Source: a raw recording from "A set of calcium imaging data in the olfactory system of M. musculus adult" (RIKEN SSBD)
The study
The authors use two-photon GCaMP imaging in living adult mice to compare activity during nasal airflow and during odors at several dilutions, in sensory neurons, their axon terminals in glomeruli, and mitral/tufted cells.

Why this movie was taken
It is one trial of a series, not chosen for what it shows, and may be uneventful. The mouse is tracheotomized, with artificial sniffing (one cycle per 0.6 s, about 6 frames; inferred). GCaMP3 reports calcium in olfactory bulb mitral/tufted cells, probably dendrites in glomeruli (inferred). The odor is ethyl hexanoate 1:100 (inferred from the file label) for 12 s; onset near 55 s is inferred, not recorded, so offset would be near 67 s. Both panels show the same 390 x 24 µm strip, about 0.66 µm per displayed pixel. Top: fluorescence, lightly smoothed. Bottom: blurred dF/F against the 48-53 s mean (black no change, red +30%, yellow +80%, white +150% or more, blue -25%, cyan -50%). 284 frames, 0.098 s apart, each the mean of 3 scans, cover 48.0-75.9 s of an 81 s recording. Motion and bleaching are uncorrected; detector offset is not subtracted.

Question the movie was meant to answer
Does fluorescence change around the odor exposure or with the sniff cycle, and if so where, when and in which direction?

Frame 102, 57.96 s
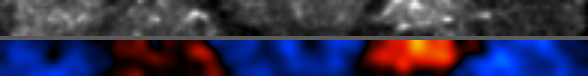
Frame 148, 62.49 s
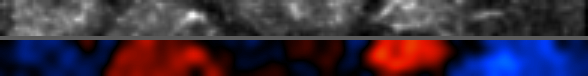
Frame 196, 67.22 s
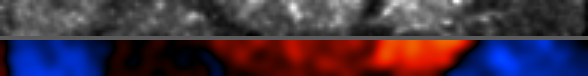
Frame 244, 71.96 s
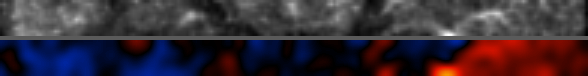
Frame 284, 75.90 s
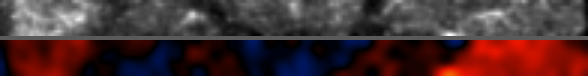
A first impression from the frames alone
Three-stage response: two sniffs of excitation, sustained suppression, then a slow rise that outlasts the odor. Seen: these tufts rise about 15% on the first two odor sniffs. They then drop 15-20% below baseline, and their sniff ripple falls to about a third. From about 67.5 s they climb smoothly over about 3 s to 15-20% above baseline and stay raised to the end, with the ripple restored. The rise is far slower than GCaMP3 kinetics and too long for a brief rebound. Inference: inhibition recruited by the neighbouring glomerulus, or suppressed sensory input followed by a sensory after-effect. The ripple returns with the mean, so the airflow drive itself seems gated rather than offset. The notes say the reversal repeats in other trials of this field.

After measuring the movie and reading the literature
Odor silences one glomerulus, which then rebounds
In one spot of a mouse's smell-processing centre, an odor briefly excited the nerve-cell branches, then quieted them for about ten seconds, and after the inferred end of the odor their calcium signal climbed over 3-4 seconds to well above its starting level and was still raised when the clip ended, in 4 of 4 trials of the same field.

Missing first: there is no blank-valve trial, other odor, depth reference or sensory recording here, and stimulus times are inferred. What follows is one area, in one field, in four trials of one odor at one dilution.

A glomerulus is a ball of neuropil where sensory axons of one receptor type meet mitral and tufted cell dendrites. At the right end of the strip a glomerulus-sized area lies beside one that ethyl hexanoate excites. Its calcium pulses with each artificial sniff even before odor.

The three-stage response is seen in 4 of 4 trials. In the main trial the area rises for two sniffs (peak +33%), falls by half at 56.6 s and sits at -39% until about 67 s. It then climbs from 67.9 to 70.8 s and averages +40% at 72.2-75.9 s. The others give -33 to -37% and +36 to +45%. Of 132 small tiles, 125 both fall and rise. The signal stays above baseline for 6.4-6.8 s, until the excerpt ends; its decay is not shown, but every trial starts low again.

Processing is an unlikely source. Averaging three scans and lightly blurring cannot create a rise lasting seconds. The offset in the colour panel halves percentages but keeps sign and timing. Correcting shifts changes nothing, and a larger shift than measured moves the value under 3%. Depth was not measured, though the dendrite pattern persists and neighbours do not share the sequence. Specificity is weaker in trial 20, where two other glomeruli also end 12-23% up.

The first reader's interpretation is partly supported. Ripple falls to 0.32-0.45 during odor, as weakened airflow drive would give, but unseen static background prevents proof of gating. After odor ripple is only 1.04-1.13 of normal while the mean is 36-45% up, so the late rise looks like added tone; indicator nonlinearity could contribute.

Cause is untested. Swings of the excited neighbour explain little, but four trials cannot exclude inhibition, especially from unseen glomeruli. I lean slightly to altered sensory drive (40%) over bulb inhibition (37%). One paper reports joint glutamate and calcium suppression, yet in anesthetized mice it found more calcium than glutamate suppression, and suppressed inputs are rare elsewhere.

The nearest opened paper, PMC8474650, reports rare suppressed and off mitral/tufted glomeruli; rebound after inhibition is printed for juxtaglomerular neurons. What remains is the full sequence with a slow, lasting rise. The source paper was not readable and may plot it, so this is a new case of a known kind.

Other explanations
1. Bulb inhibition from other active glomeruli, with release and rebound; about 37%. For: D decays to baseline near 68.2 s, when the rise begins; PMC11908152 needs interglomerular inhibition for some response types. Against D as a graded source: its dF/F varies 1.8-2.7 fold within the odor, with residual slope -0.022 and correlations -0.64, -0.21, -0.26, +0.30. B correlates +0.59, -0.26, +0.57, +0.83, mostly the wrong sign for inhibition. But 3 of 4 D correlations are negative and the sample is four trials, so this does not refute inhibition; a saturated or unseen source fits.

2. Slow intrinsic or intraglomerular change on release, or neuromodulation; about 12%, for the overshoot. The rise looks additive. C and D also end high in trial 20, so a slow field-wide component may contribute there.

3. Falling residual odor passing through an excitatory range; about 8% alone. For: excitation-suppression-excitation order and slow start. Against: D has already reached baseline.

4. Motion, focus, bleaching or scattered light; under 3%. Scattered light from D would add signal during odor, the opposite sign.

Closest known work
Nearest opened: PMC8474650 (by passages), same cell class and compartment. Of 500 mitral/tufted glomerular measurements, 28 had on+off responses, 2 off, 2 off then suppressed, 9 suppressed. Left as new: excitation, then suppression, then a slow rise still present 6 s after crossing baseline, with near-normal sniff ripple; not described in the passages read.

PMC3578271 (opened): odor-inhibited juxtaglomerular neurons; 4 of 7 rebounded in firing above prestimulus rate, but resumed rapidly after short pulses; 2% of responding glomerular regions had OFF responses.

PMC8059884 (by passages): biphasic responses; paired glutamate and calcium suppression; its suppression window ends 0.5 s after offset.

PMC4219419 (by passages): occasional mitral off responses, none in almost 1000 external tufted cell-odor pairs.

PMC11908152 (by passages): suppressed and non-monotonic mitral/tufted glomeruli; no post-odor rise in passages returned.

PMC7335155 (by passages): inhibitory responses in sensory neurons.

PMC13116878 (by passages): airflow and sensory firing sustain basal glomerular activity.

PMC4585128 (not opened; abstract): habituation after 30 s odor reflects reduced input.

Patterson et al. 2013 on odor afterimages: a remembered lead, not found in a check and not tested.

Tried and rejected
In-plane motion, clipping, repeated frames and bleaching as causes. Graded inhibition by D as the whole explanation: no consistent trial-residual correlation, but weak power. Simple multiplicative recovery: ripple does not scale with the mean after odor. My earlier statement that ripple recovers before the mean is withdrawn: at 67.2-69.2 s it is 37-73% of normal, barely above its odor level in trial 20, while the mean is also moving. My earlier statement that D fluctuates more than twofold in every trial is corrected to 1.8-2.7 fold in dF/F. Phase was computed at one fixed frequency and is not claimed. The script of a check failed after its first trial and was rerun. The last search was refused.

